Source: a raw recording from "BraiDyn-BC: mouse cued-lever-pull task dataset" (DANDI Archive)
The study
25 water-restricted, head-fixed mice were imaged over 15 sessions while learning to pull a lever with the right forelimb within 1 s of a tone and hold it for water. The collection was made to relate cortex-wide activity to movement and to behavioural change during learning.

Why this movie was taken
It is one excerpt of many, not chosen for its content: training day 10, awake female VG1-GC#129 (VGluT1-Cre::Ai162, 168 days). GCaMP6s in excitatory neurons reports population calcium through intact skull, not single cells. Left panel: blue-excited fluorescence. Right panel: blue minus violet dF/F against each pixel's 25th percentile, -5.9% (black) to +20.3% (white); some blood-flow signal remains on vessels. Olfactory bulbs top, visual cortex bottom, left hemisphere left. 0 to 59.4 s, about 0.3 s per frame (9 raw frames averaged); spatial scale not recorded. Tones with successful pulls: 3.8, 19.3, 25.3, 50.7, 57.0 s; missed tones: 30.8, 35.5 s; water: 4.1, 19.7, 25.6, 51.1, 58.0 s. Pulling bouts: 4.1-16.0, 19.7-21.2, 25.6-26.4, 37.9-40.4, 41.8-45.1, 46.8, 51.1-52.1, 57.9-58.7 s. Main licking: 4.0-11.2, 19.6-22.9, 23.8-32.3, 51.2-55.2, 57.9-59.4 s. Body movement is highest at 36-38 s.

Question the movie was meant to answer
Does activity across the dorsal cortex change around tones, pulls, licking, water and body movement, and if so where and when?

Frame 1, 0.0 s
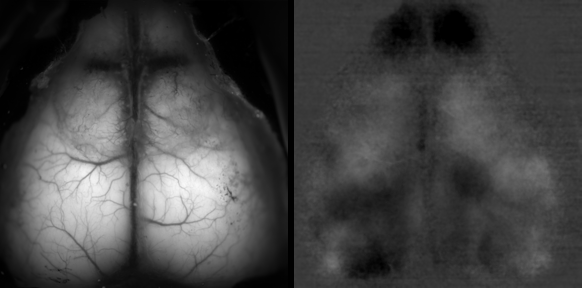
The dorsal cortex of an awake mouse is seen here through intact skull. Glutamatergic neurons express GCaMP6s, so spiking and synaptic input that admit calcium raise fluorescence, pooled over many cell bodies and their processes. The sheet runs from the olfactory bulbs through frontal and motor cortex to somatosensory, midline retrosplenial and posterior visual areas. In other mouse work, movement and arousal engage much of this sheet at once. The experiment asks whether tone, right-forelimb pull, licking and water add distinct patterns. Left forelimb motor cortex is the expected contralateral controller, while licking should involve both hemispheres. GCaMP6s decays slowly, so closely spaced events will blend.

No tone, pull or reward has occurred yet in this excerpt, but the cortex is not silent. Excitatory populations in frontal-motor cortex of both hemispheres sit modestly above their low-activity reference, as do right lateral, probably somatosensory, cortex and both posterolateral margins. A right parietal or medial somatosensory patch and left posterior, probably visual, cortex are low, and the bulbs are lowest. This uneven pattern probably reflects spontaneous activity, posture or small movements, or a decaying earlier event. A single frame cannot separate these, and residual blood-flow signal may deepen the bulb minimum.

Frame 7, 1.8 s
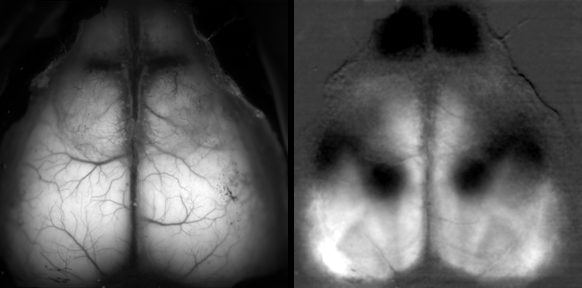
Excitatory populations in posterior and midline cortex switch on together in both hemispheres, about 2 s before the first tone and with no listed pull or licking. Activity first subsides across most of the sheet by 0.6 s, consistent with GCaMP6s decaying as earlier firing wanes. Posterolateral visual foci flicker at 0.9 s and return by 1.5 s. By 1.8 s visual, retrosplenial and medial frontal cortex are all 10-20% above reference, strongest at the left posterolateral edge.

Paired medial patches, probably hindlimb or trunk somatosensory cortex, stay low, as does a more lateral somatosensory band. This selective recruitment argues against uniform cortical arousal. The load sensor averages only a fifth of its session mean over 0-2 s, so the event probably arises within a still animal rather than from body movement; an eye movement or visual input is not excluded. In other awake mice, visual and retrosplenial cortex can be co-active spontaneously (PMC12894671). Skull-edge lines mark a minute displacement, which would not produce such broad, area-shaped increases.

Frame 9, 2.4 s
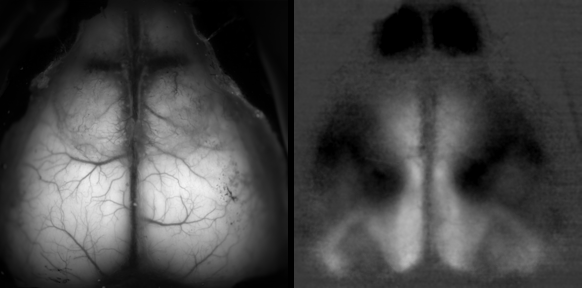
The posterior event is fading unevenly, leaving a bilateral midline network as the most active part of the sheet, still 1.4 s before the first tone. Excitatory populations in lateral visual and posterior parietal cortex lose most of their rise by 2.4 s, including the left posterolateral focus, while retrosplenial and medial frontal cortex decline less. Within posterior cortex, a low territory on each side, probably primary visual cortex, is now framed by a more active rim, probably higher visual areas.

The low somatosensory territory widens. The trunk or hindlimb patches deepen at 2.1 s, then partly recover, while probable barrel cortex sinks and joins them in one low zone. Input to sensory cortex has probably waned while recurrent exchange sustains the midline areas, which often co-fluctuate in other mouse work; slow GCaMP6s decay alone should not produce this regional difference. The skull-edge lines fade too, but the load sensor stays far below its session mean, so body movement is an unlikely driver of the earlier peak.

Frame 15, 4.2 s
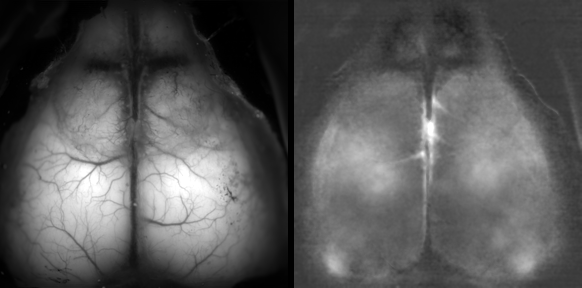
Excitatory populations switch from a posterior-midline pattern to a sensorimotor one as the mouse begins the trial. Visual, retrosplenial and medial frontal cortex first surge again at 2.7-3.0 s, so the fading described at 2.4 s was only a lull and is weak evidence for self-sustained midline activity. Visual cortex then collapses by 3.3 s, perhaps too fast for GCaMP6s decay alone. The load sensor stays below half its session mean, so imperfect blood correction is a likelier contributor than body movement.

Activity also spreads into lateral frontal cortex by 3.3 s, before the 3.8 s tone, suggesting anticipation or small unlisted orofacial movement rather than a tone response. Somatosensory cortex fills in from 3.6 s. By 4.2 s, just after licking, pulling and water begin, its formerly low medial patches are local maxima, probably reflecting limb and trunk feedback. The left response is somewhat stronger and extends further anterolaterally, as right-forelimb use predicts, but bilateral recruitment also fits posture and licking. Posterolateral visual foci persist. The sharp midline-vessel signal jumps as licking starts and is probably vascular or displacement-related, not neuronal.

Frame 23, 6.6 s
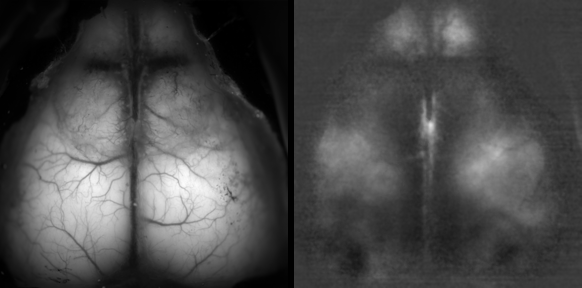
Excitatory activity peaks in somatosensory cortex just after pull and water onset, then contracts to it even though pulling and licking continue, so most of the sheet follows the start of the action rather than its duration. Both medial limb or trunk patches surge by 4.5 s and reach nearly 20% at 4.8 s. The left response extends into a lateral band by 5.1-5.4 s, then wanes while the right medial patch, after a dip, reaches a second peak at 5.7 s.

By 6.3 s frontal, retrosplenial and visual areas have dropped sharply, and right somatosensory cortex, probably including barrel cortex, is now stronger than left. The left bias noted at 4.2 s was therefore brief and is weak evidence for right-forelimb control; left-sided touch, whisking or posture may drive the later right response.

The olfactory bulbs begin to rise at about 3.9 s, as the trial starts, peak near 5.7 s and stay high, probably through sniffing or reward-related input to mitral and tufted cells. The rise starts before the water drop, so water alone cannot trigger it. Delayed blood flow could contribute to its later part and to the cortical drop.

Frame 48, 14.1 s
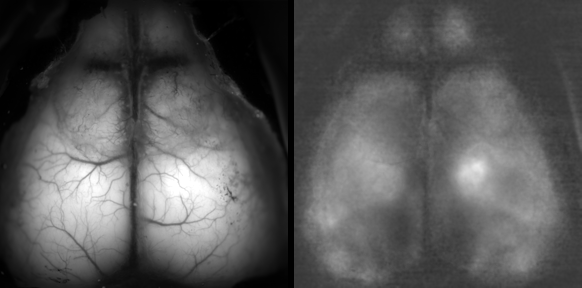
Excitatory activity waxes and wanes in separate episodes within one long bout of lever pulling, so pulling alone does not set the cortical state. During licking, it contracts by 9.0 s to a bilateral lateral band, probably orofacial sensorimotor cortex, while midline and visual areas sink. A broad rise including visual cortex, larger on the right, follows at 9.6-10.2 s, then subsides. This and another broad rise at 14.1 s weaken my earlier claim that most of the sheet follows action onset.

By 12.9 s, after main licking ends, the lateral band is nearly gone and lateral frontal activity has also fallen, as orofacial roles predict, and left visual cortex is active almost alone. At 14.1 s, right medial somatosensory cortex peaks sharply, with a weaker left partner, without a tone or water but just after brief licking at 13.3-13.7 s. A left-hindlimb or trunk adjustment is probable, since the load sensor doubles its session mean over 14-16 s. The midline-vessel signal flares at 9.6-10.2 s and with the brief lick bouts, so it follows licking rather than cortical recruitment. The bulbs decline to a low by 12.9 s, then partly recover, fitting waning reward-related sniffing or slow blood flow.

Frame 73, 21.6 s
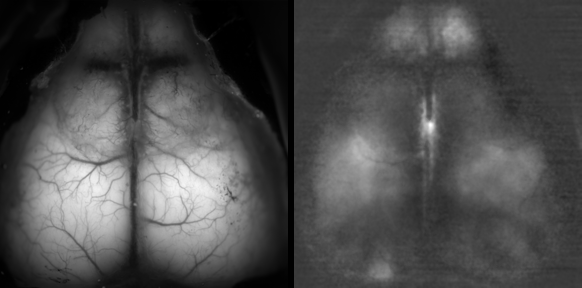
Excitatory populations go through a full cycle here, from a strong somatosensory response late in the pulling bout, to a quiet state around the next tone, to renewed recruitment with the second rewarded action. The right medial limb or trunk focus of 14.1 s grows by 15.3 s into bilateral somatosensory bands that persist at 16.5 s, just after release. They reach back into barrel cortex, which climbs to 16-17% at 16.2 s without recorded licking. Whisking, changing grip and posture probably supply this feedback, as body movement is raised at 14-16 s.

Most cortex is low by 19.2 s, except lateral somatosensory and posterior visual remnants. The posterior-midline surge before the first tone is therefore not needed for a successful pull. By 20.4 s, with pulling, licking and water overlapping, frontal cortex and both medial patches are active again. By 21.6 s frontal activity has fallen by about half while licking continues, repeating the onset-weighted pattern of the first trial.

The bulbs are high at 15.3-16.5 s without water or main licking, which weakens my reward explanation; changing sniffing or blood volume could explain this and their deep pre-tone minimum. The sharp midline signal returns with licking, probably through lick-related displacement or vascular change.

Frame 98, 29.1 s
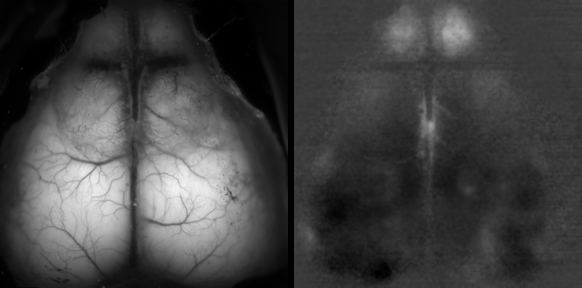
Excitatory activity moves from somatosensory to visual cortex after the second trial, returns through frontal to somatosensory cortex with the third rewarded pull, then falls across most of the cortex. By 22.8 s, after lever release, the somatosensory bands have faded and a rim of left visual cortex is active. By 24.0 s both visual cortices are high, left more so, and they remain high at 25.2 s, just before the tone. Arousal, eye movement or whisking could drive this, but the tone cannot.

Lateral frontal cortex peaks first, at 26.1 s, during the pull and licking, reaching 11-13% on the two sides. At 26.7 s, just after the pull, both medial limb or trunk patches peak, the left patch larger, so motor or orofacial commands probably precede limb feedback. Only weak remnants persist at 27.9 s. By 29.1 s lateral somatosensory and visual cortex are very low although licking continues, leaving faint anterolateral frontal activity. The lateral band I called orofacial therefore need not stay strongly active through licking.

The bulbs brighten as cortex falls, again after water, probably with sniffing. Delayed blood flow may deepen the cortical low.

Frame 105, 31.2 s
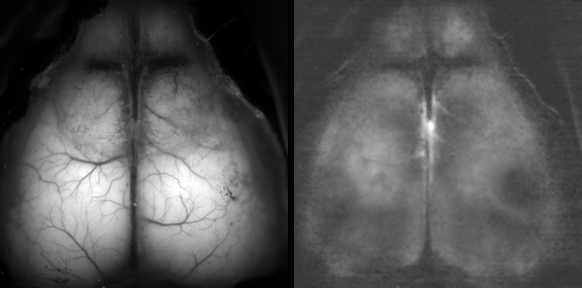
Excitatory populations across both hemispheres activate abruptly just after a tone the mouse misses, so broad sensorimotor recruitment does not require a registered pull. Visual cortex recovers first, from 29.4 to 30.0 s, while somatosensory cortex stays low and deepens on the right. This posterior rise precedes the 30.8 s tone, so it is probably spontaneous or arousal-related.

Between 30.9 and 31.2 s, frontal and somatosensory cortex rise together, most strongly in the left limb territory, extending anterolaterally toward probable forelimb cortex, while a right lateral patch, probably barrel cortex, remains low. The tone may have triggered an aborted or subthreshold right-forelimb movement, but a postural adjustment or startle fits too. Licking was already under way, so it alone does not explain the sudden jump. Skull-edge lines reappear, suggesting displacement, which could add to the jump but would not by itself create the regional pattern.

The midline-vessel signal also flares at 29.4 s, during licking, while most cortex is low, so it is a poor guide to neuronal recruitment. The bulbs dim somewhat by 31.2 s although licking continues.

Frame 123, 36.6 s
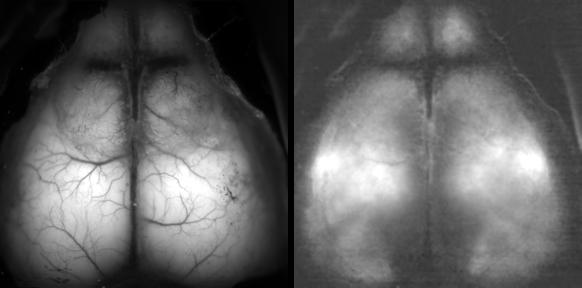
Excitatory populations make two large sensorimotor responses after missed tones, with no registered pull or water, so their size does not report success. By 32.1 s, as licking ends, both medial limb or trunk territories surge, the left larger and extending anterolaterally, after frontal recruitment peaks at about 31.8 s. Frontal activity drops first, while the medial patches persist through 34.2 s, halve by about 34.8 s and keep falling. The load sensor is well above average at 32-34 s, so bodily effort and postural feedback probably sustain them; the left bias fits an unregistered right-limb attempt.

At 35.4 s lateral frontal cortex is low and only weak somatosensory activity remains. From 35.7 s, just after the second missed tone, somatosensory, frontal and visual cortex climb together while the mouse licks at 35.4-36.2 s, so the miss was not an absence of response. By 36.6 s, as body movement enters its maximum, this rise peaks, while retrosplenial cortex stays lower. New bilateral lateral foci, probably face or tongue-jaw cortex, suggest that orofacial movement joins limb and trunk movement.

The bulbs peak around 33.0 s, again outlasting frontal activity; sniffing or slow blood flow could explain this without reward.

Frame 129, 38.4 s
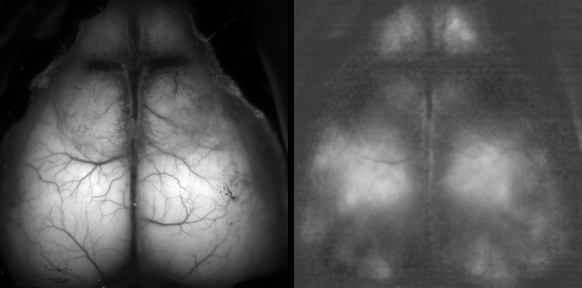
Excitatory activity contracts from a broad sensorimotor response to paired medial somatosensory territories while body movement is still near its maximum. Frontal cortex falls fastest, halving by 37.2 s, and its lateral parts become a low zone by 37.8-38.4 s, leaving faint medial remnants. The lateral face or tongue-jaw foci fade unequally: the right loses about a third by 37.2 s and over half by 37.8 s, while the left stays strong to 37.8 s, so orofacial or left-sided sensory drive outlasts the initial burst. The medial limb or trunk patches dim only gradually and stand out as compact, nearly symmetrical domains by 38.4 s, fitting sustained postural or limb feedback plus slow GCaMP6s decay. Visual cortex shrinks to small posterior foci.

The uncued pull at 37.9 s brings no new frontal rise or left bias, so a registered pull need not evoke the broad response seen at rewarded pulls. The larger body movement may have displaced the lever, or a small motor signal may be hidden by decay. Delayed blood flow may deepen the lateral frontal low; the bulbs remain high without licking or water.

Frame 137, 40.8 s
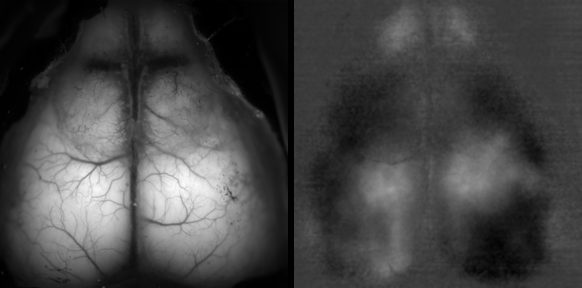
Excitatory activity wanes slowly through the uncued pull, then drops outside the medial patches and splits left from right around lever release. The paired medial limb or trunk patches dim gradually to 39.9 s, too slowly to be GCaMP6s decay alone, so continued grip or postural feedback probably sustains them; body movement is still well above average at 38-40 s. They remain about 7% above reference on both sides at 40.8 s. A small left anterolateral focus, perhaps forelimb or face cortex, lingers through 40.2 s and is gone by 40.8 s. It could be a weak right-forelimb component, but there is still no broad frontal rise.

By 40.5 s lateral frontal cortex sinks on both sides. A narrow strip switches on along the medial edge of left visual cortex, probably medial higher visual areas or adjoining retrosplenial cortex, while right visual cortex becomes very low by 40.8 s. Right somatosensory activity now reaches further anterolaterally than left, perhaps from left-body or whisker input, although the medial patches are nearly equal. Delayed blood flow could deepen the lows, but would not readily explain this asymmetry. The bulbs dim from 39.9 s.

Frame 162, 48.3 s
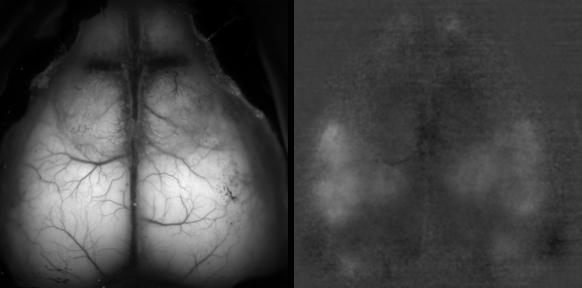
Excitatory populations respond briefly and broadly as an uncued pull and brief licking begin together, go quiet as pulling continues, then activate lateral somatosensory cortex. From the deep frontal and right visual lows at 41.4-41.7 s, activity climbs within 0.6-0.9 s across lateral frontal, lateral somatosensory and visual cortex in both hemispheres, peaking near 42.3-42.6 s at about 4% frontally and 5-8% laterally. Licking at 41.8-42.2 s may explain much of the frontal part. The left medial patch rises little, and the midline-vessel flare fits licking. By 43.2-44.4 s frontal, left lateral and left visual cortex are low again, so the continued pull does not hold the response.

A right lateral focus, probably barrel cortex, is present by 44.4-45.9 s. A left patch appears by 46.5 s, before the brief 46.8 s pull, and both grow into large lateral bands that peak at 47.7-48.0 s, with a small frontal rise, and weaken by 48.3 s. Whisking, facial movement or touch probably drives them, since no licking is recorded and the foci preceded that pull. The bulbs fall to a deep minimum at 46.8-47.1 s and largely recover by 48.3 s, perhaps with changing sniffing or blood volume.

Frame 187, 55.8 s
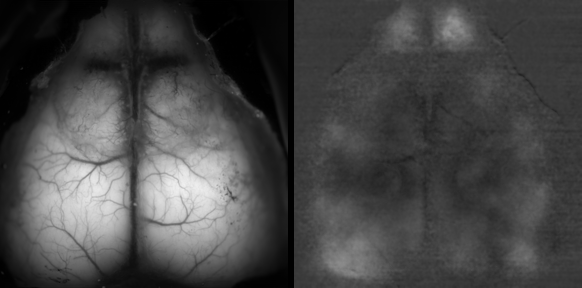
Excitatory populations pass through another quiet pre-tone state, a broad action response, then sustained frontal activity that lasts as long as licking. By 49.5 s the lateral somatosensory bands shrink as retrosplenial cortex and, more weakly, medial frontal cortex rise on both sides, with left visual foci. By the 50.7 s tone, lateral frontal and somatosensory cortex are very low, with retrosplenial and visual activity remaining, strongest in right medial visual cortex. This resembles the quiet state at 19.2 s, though lateral somatosensory activity had persisted then.

Frontal cortex responds first, by 51.3-51.6 s as pulling and licking begin, while left barrel cortex stays low. By 52.2 s, just after the rewarded pull, somatosensory cortex joins bilaterally, the left medial patch larger, as right-forelimb use predicts. The medial patches fade by 53.4 s, but lateral frontal cortex holds about two-thirds of its peak until 55.5 s and falls by 55.8 s, just after licking stops at 55.2 s, fitting an orofacial motor role.

At 55.8 s visual cortex is higher on the left; it rose from about 54.9 s, before licking ended, so arousal, eye movement or whisking may contribute. The bulbs swing from a deep low to high, probably through sniffing or blood volume. The midline-vessel flare fades after licking, fitting lick-related displacement or vascular change.

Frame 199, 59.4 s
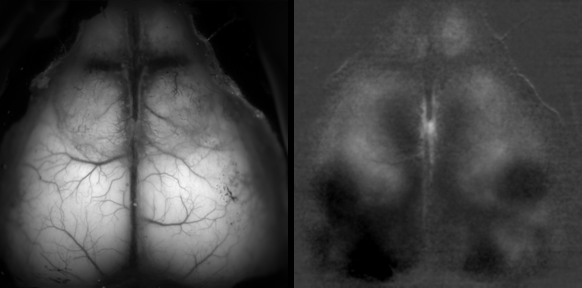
Excitatory populations in lateral frontal cortex switch on before the final pull, posterior and midline cortex surge as it starts, and somatosensory cortex follows. At 56.1-56.4 s visual cortex is active, especially on the right, and somatosensory cortex is low. The mouse licks at 56.1-57.1 s, and by the 57.0 s tone frontal cortex is high on both sides alongside posterior retrosplenial cortex. Frontal activity persists at 57.6 s, before the 57.9 s pull; premature licking probably contributes, so preparation, licking and tone cannot be separated.

At 57.9 s visual, retrosplenial and medial frontal cortex surge within 0.3 s, strongest at the left posterolateral edge, while medial somatosensory cortex stays low. This repeats the pattern of 1.8 s, now with pull, licking and water, and fades mostly by 58.5 s. By 58.8 s both medial limb or trunk territories have joined frontal cortex. At 59.4 s, after release, activity contracts toward them and the anterolateral limb territory, larger on the left, while visual and barrel cortex are low on both sides, especially the left, despite licking.

The midline flare at 56.4 s again coincides with licking. Across this excerpt, rewarded actions consistently recruit sensorimotor cortex, but missed tones and body movement can too, so the pattern is not reward-specific.

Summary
Excitatory neurons of the dorsal cortex, reported as pooled GCaMP6s calcium, shift among a few recurring regional patterns. Visual, retrosplenial and medial frontal cortex surged at 1.8-3.0 s, before any listed event and with little body movement, and again at 57.9 s as the last pull began. Around rewarded pulls (4.2-6.6, 20.4, 26.7, 52.2, 58.8 s), frontal cortex and paired medial somatosensory territories, probably limb or trunk, became active in both hemispheres. Lateral frontal activity followed licking (to 55.5 s in the fourth trial); medial somatosensory activity followed body movement, probably through feedback. Near the tones at 19.3 and 50.7 s most cortex was quiet, but frontal cortex was already high at 57.0 s, with licking.

Missed tones were also followed by large responses (31.2-32.4, 36.6 s), both with raised body movement. Uncued pulls varied: none of this at 37.9 s, but a brief broad rise with licking at 42.3 s. Barrel cortex was strongest at 16.2 s, without recorded licking. The bulbs swung slowly from low (0.0 s) to high (6.6, 29.1 s), through sniffing, blood volume or both.

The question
Partly answered. Activity changes around rewarded pulls, mainly in bilateral frontal and medial somatosensory cortex within about 1 s of onset. Lateral frontal cortex averages about 4% above reference during licking and under 1% otherwise; pulling is a weaker predictor. Medial somatosensory activity ranks with body movement across the clip (correlation 0.6-0.7), peaking at 32.4 and 36.6 s. Most other cortex is low during licking at 29.1 s. A left bias is sometimes present (26.7, 52.2, 59.4 s) but reverses at 6.6 s.

Tone, pull, licking and water overlap too closely to separate fully, especially with slow GCaMP6s decay. The midline-vessel signal follows licking and is probably not neuronal. Missed tones show that pull and water are unnecessary, but do not isolate sound from movement. Five rewarded trials in one mouse cannot show learning.

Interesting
1. Lateral frontal cortex tracks licking, whether rewarded (51.3-55.5 s), uncued (42.3 s) or before a tone (57.0 s). It lies near tongue-jaw motor cortex, which is needed for contralateral licking in other mice (PMC6859494). Confidence is moderate for the association, also seen in three other awake clips of this collection, and low for cause, since lick-related displacement may add. Compare licking with and without pulling, filming tongue and jaw, then silence this area.

2. A posterior-midline surge recurs in different contexts: stillness (1.8-3.0 s), a weaker version at 49.2-49.5 s, and pull onset (57.9 s). It could be an internal state shift or visual input. Confidence is high for the pattern, low for its cause. Track pupil and eyes, repeat in darkness, and record hippocampus.

3. Barrel cortex dissociates from limb cortex: low while limb or frontal areas rise (right at 31.2 s, left at 51.6 s, both at 58.5-59.4 s), yet active at 16.2 and 47.7 s without licking. Whisker input may be absent or suppressed during some actions. Confidence is moderate for the pattern, low for the mechanism. Film whiskers, map barrels in the same mouse, and image inhibitory neurons.

